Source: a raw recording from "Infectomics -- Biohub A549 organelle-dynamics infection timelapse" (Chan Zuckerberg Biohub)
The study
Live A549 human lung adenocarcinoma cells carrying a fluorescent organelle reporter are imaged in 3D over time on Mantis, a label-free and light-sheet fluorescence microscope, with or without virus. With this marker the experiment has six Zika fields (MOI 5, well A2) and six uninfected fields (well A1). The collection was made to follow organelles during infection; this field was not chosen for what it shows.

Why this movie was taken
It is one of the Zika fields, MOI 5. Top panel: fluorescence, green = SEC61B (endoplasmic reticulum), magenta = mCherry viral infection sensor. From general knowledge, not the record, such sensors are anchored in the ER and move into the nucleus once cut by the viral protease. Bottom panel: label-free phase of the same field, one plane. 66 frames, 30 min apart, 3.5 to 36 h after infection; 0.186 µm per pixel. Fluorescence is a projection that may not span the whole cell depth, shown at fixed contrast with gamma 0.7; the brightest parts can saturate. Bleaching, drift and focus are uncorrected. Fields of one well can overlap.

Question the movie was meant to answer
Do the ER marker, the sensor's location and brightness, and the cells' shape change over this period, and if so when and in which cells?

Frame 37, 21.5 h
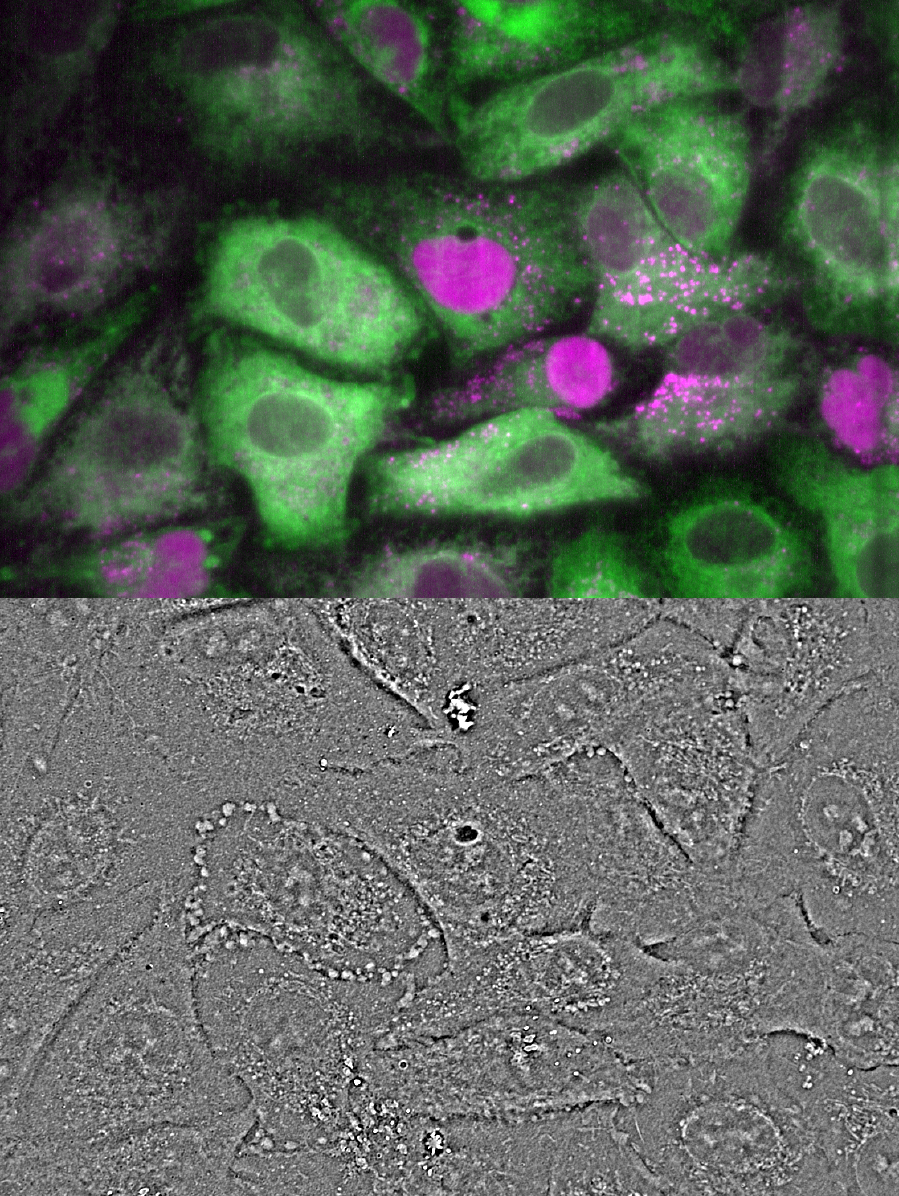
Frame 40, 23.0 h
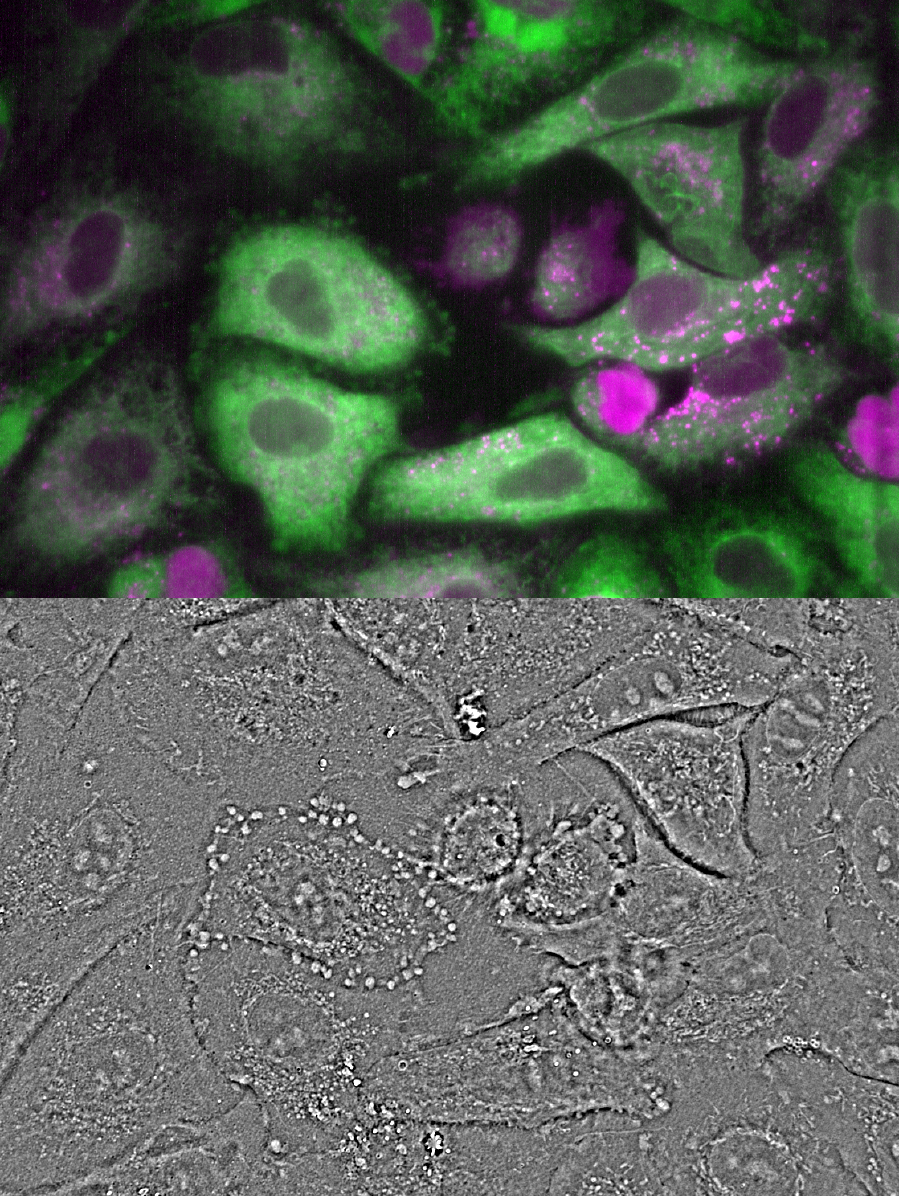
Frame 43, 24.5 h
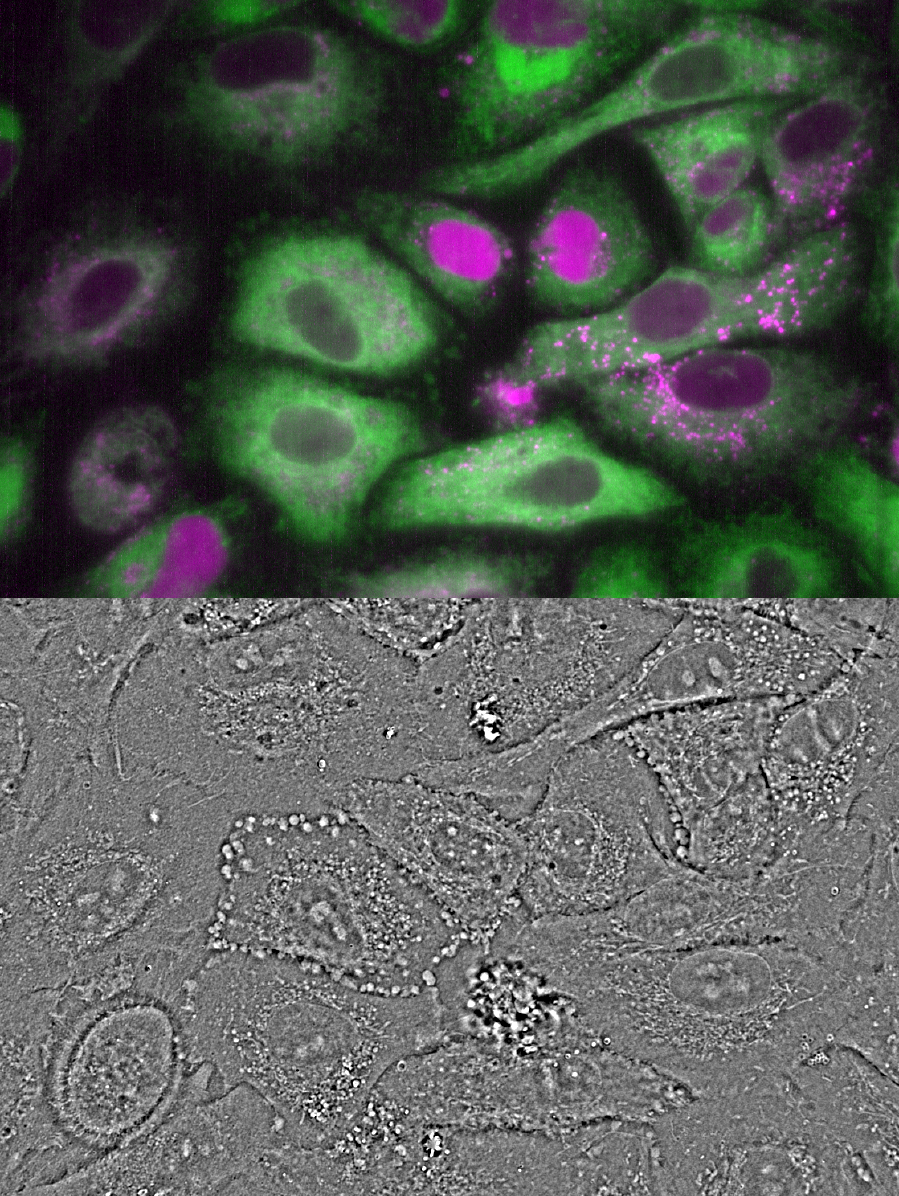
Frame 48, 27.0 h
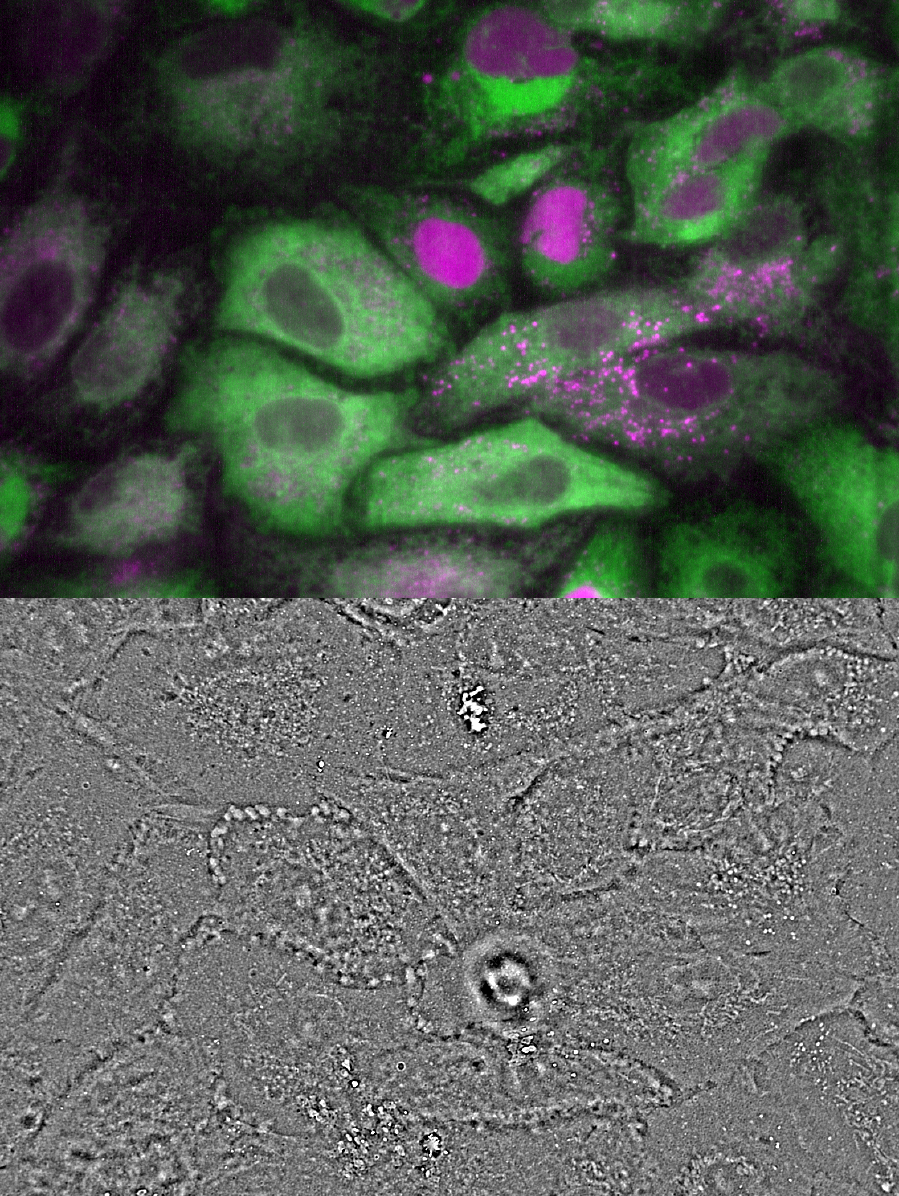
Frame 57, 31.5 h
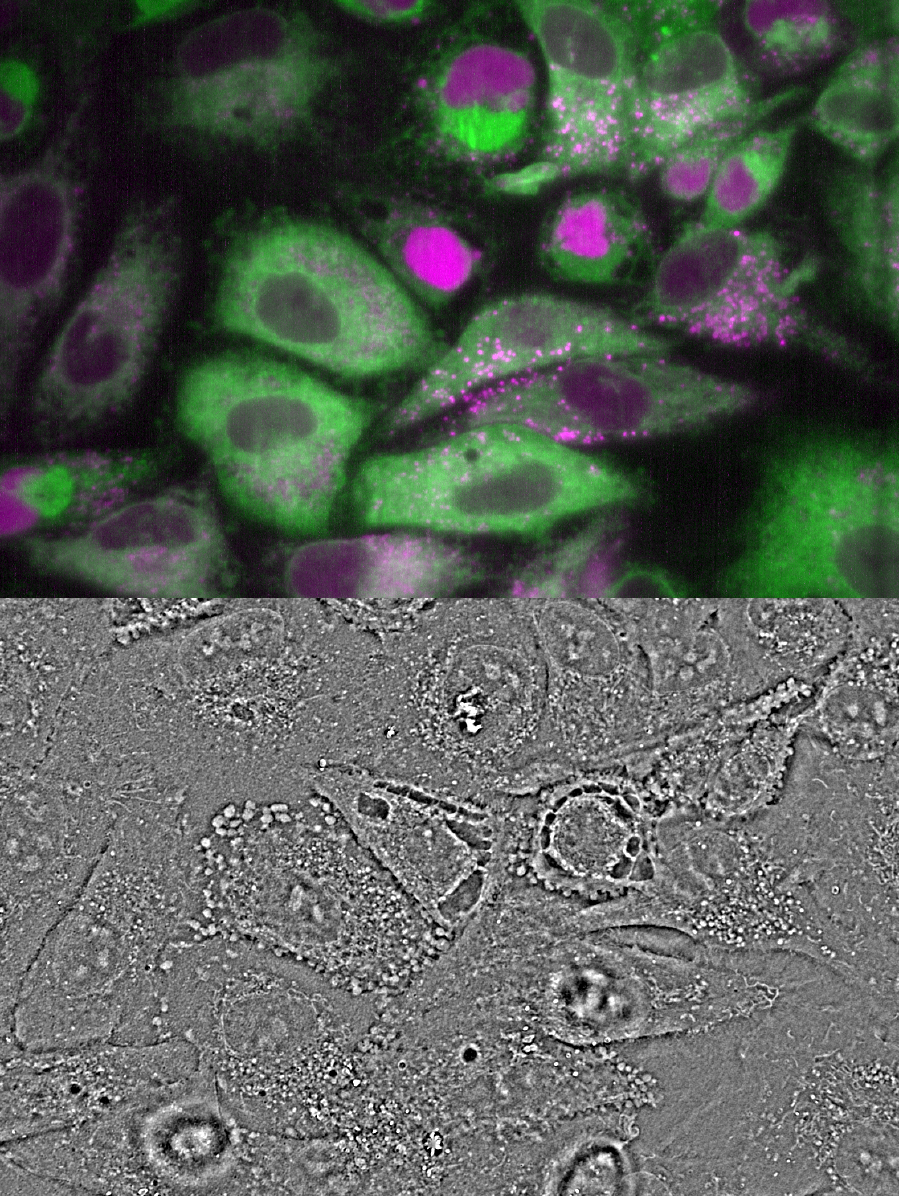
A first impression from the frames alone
A dense one-sided ER mass survives mitosis and passes mostly to one daughter. Frames show a SEC61B-dense body beside a flattened, sensor-positive nucleus from about 20 h. The body frays as nuclear mCherry spreads through the cell at 33.5 h. Two bodies follow at 34.5 h and two refilled nuclei at 35 h, with most of the dense ER in one daughter. Zika is known to gather ER into perinuclear replication compartments. That such a compartment persists through division and is inherited unequally is inference, but it would give sister cells different viral loads. An overexpression-driven ER aggregate remains possible, although uninfected fields reportedly lack such masses.

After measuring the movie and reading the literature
Zika-clustered membranes can pass unequally to daughter cells
In two of three dividing Zika-infected cells that carried a dense lump of internal membrane beside the nucleus, nearly all of the lump went to one daughter, while in the third the lump mostly came apart; in one of the two, the short-changed daughter later grew its own.

Zika virus draws the cell's endoplasmic reticulum (ER) into a dense cluster next to the nucleus. What happens to that cluster if the infected cell divides was not found in the papers searched. The cause of the masses here is not tested: there is no viral stain, no z-stack and no centrosome marker.

Three mass-bearing mitoses were found by eye, in two fields of one well. In two of three the mass went nearly all to one daughter; in the third it mostly came apart.

In the main movie, from 20 h an ER-marker mass sits against a nucleus containing the cleaved sensor. At 33.5 h the sensor floods the cytoplasm, the sign that the nuclear envelope has opened, and the mass remains. Two cells are present at 34.5 h, and both nuclei have taken the sensor back by 35 h; phase agrees. Only the upper daughter then has a compact mass. At 36 h the split is about 85:15, or 78:22 to 89:11 depending on threshold. The body's signal falls from 1860 to 401 during division and returns to 1173. Dispersal or the partial-depth projection could each cause that dip.

In field_A_2_000001 a mass and a satellite persist in a rounding cell; the sisters hold about 89:11, and soon only one has a clear body. In the third event, same field, the mass mostly disperses, a remnant lies in one daughter, and both re-form bodies later.

Such masses were present in four of four Zika fields viewed and in neither of two uninfected fields. With sensor activation and gradual compaction, that favours virus-driven clustering over a marker artefact. PMC10754076 describes such compartments, but the passages found do not treat division. The closest precedent for inheritance is the huntingtin aggresome (PMC1750924).

Several measurements speak against a wider claim. Total ER marker is also uneven between control sisters (33:67, 59:41, 37:63), and dense-pixel share and peak-to-median ratio overlap controls. The finding therefore concerns a visible compact body, not ER in general. The proposed consequence, different viral loads, is unsupported: in the second case the poor daughter had its own mass within about 8 h, and by 36 h held more than its sister (581 against 364).

Seen: unequal inheritance in two of three cells, dissolution in one, regrowth in a poor daughter. Untested: that the mass is a replication compartment, that viral machinery travels with it, and how one side keeps it. Staining sister pairs for dsRNA and NS3 just after division, with a centrosome marker, would decide.

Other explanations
1. Overexpression aggregate or organised smooth ER of SEC61B, split by chance. For: marker brightness varies between cells; the body looks striated. Against: none seen in two control fields, including very bright green cells. About 15%; only a stain would settle it.
2. Aggresome-like retention at one centrosome (PMC1750924). Compatible as the mechanism; untested, no centrosome label. About 30% as mechanism.
3. Ordinary unequal ER partition. Not excluded for total ER: control sister pairs were 33:67, 59:41 and 37:63. The dense-pixel share also fails to separate, since one control pair scored 1.00 because one sister was brighter throughout. What differs by eye is the compact body.
4. Overlying uninvolved cell. Against: the body indents and moves with the nucleus and stays inside the rounded outline. Under 3%.
5. Focus or partial-depth projection. Could well cause some of the dip at frames 62-63 and could hide a body above or below the slab in a sister. Against for the asymmetry: it holds over frames 63-66 and 39-45 in two separate cells. About 7%.

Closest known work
PMC10754076 (passages opened), nearest: live imaging shows Zika ER clusters that grow, merge and converge beside the nucleus as main replication compartments with NS proteins and dsRNA, rising from 16 h. Same: the mass, merging, timing. Differs: mitosis and daughter terms found nothing about cell division; full text not read.
PMC1750924 (passages opened): huntingtin aggresomes survive mitosis and go to one daughter with one centrosome. Same: inclusion passed to one sister without blocking division. Differs: protein aggregate, no virus or ER.
PMC9640912 (opened by search words mitosis, mitotic, daughter, cell division; no match): live ER reporter in dengue infection.
Abstracts only: PMC7708840 (Zika dense tubular ER); PMC13337110 (mitotic ER redistribution ensures symmetric inheritance); PMC4554919 (asymmetric ER in fly neuroblasts); PMC13255789 (yellow fever replicons persist in cell pools).
Left as new: watching the virus-associated ER mass through mitosis, with 2 of 3 inherited unequally and later regrowth in one poor sister.

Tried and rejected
Rejected as causes: overlying cell, saturation, repeated frames.
Measurements that went against the reading or failed: total SEC61B share does not separate mass-bearing divisions (67:33 to 79:21) from controls (up to 33:67); dense-pixel share was 1.00 in one control pair; 95th percentile over median was 3.5-6.0 in mass-rich sisters but also 5.29 in one control sister and 4.09 in a mass-poor one. The automated compact-body count was 0 in all sampled control frames but also 0 in half of the main-movie frames where a body is plain, so absence in controls rests on viewing. Sisters without a compact mass were also uneven: 62:38 (central cell, main movie), 40:60 (reticular-ER cell, field_A_2_000001). Fixed-threshold segmentation in the third case merged with neighbours and was not used, so it is judged by eye. 'Survives mitosis' as a general rule: rejected.

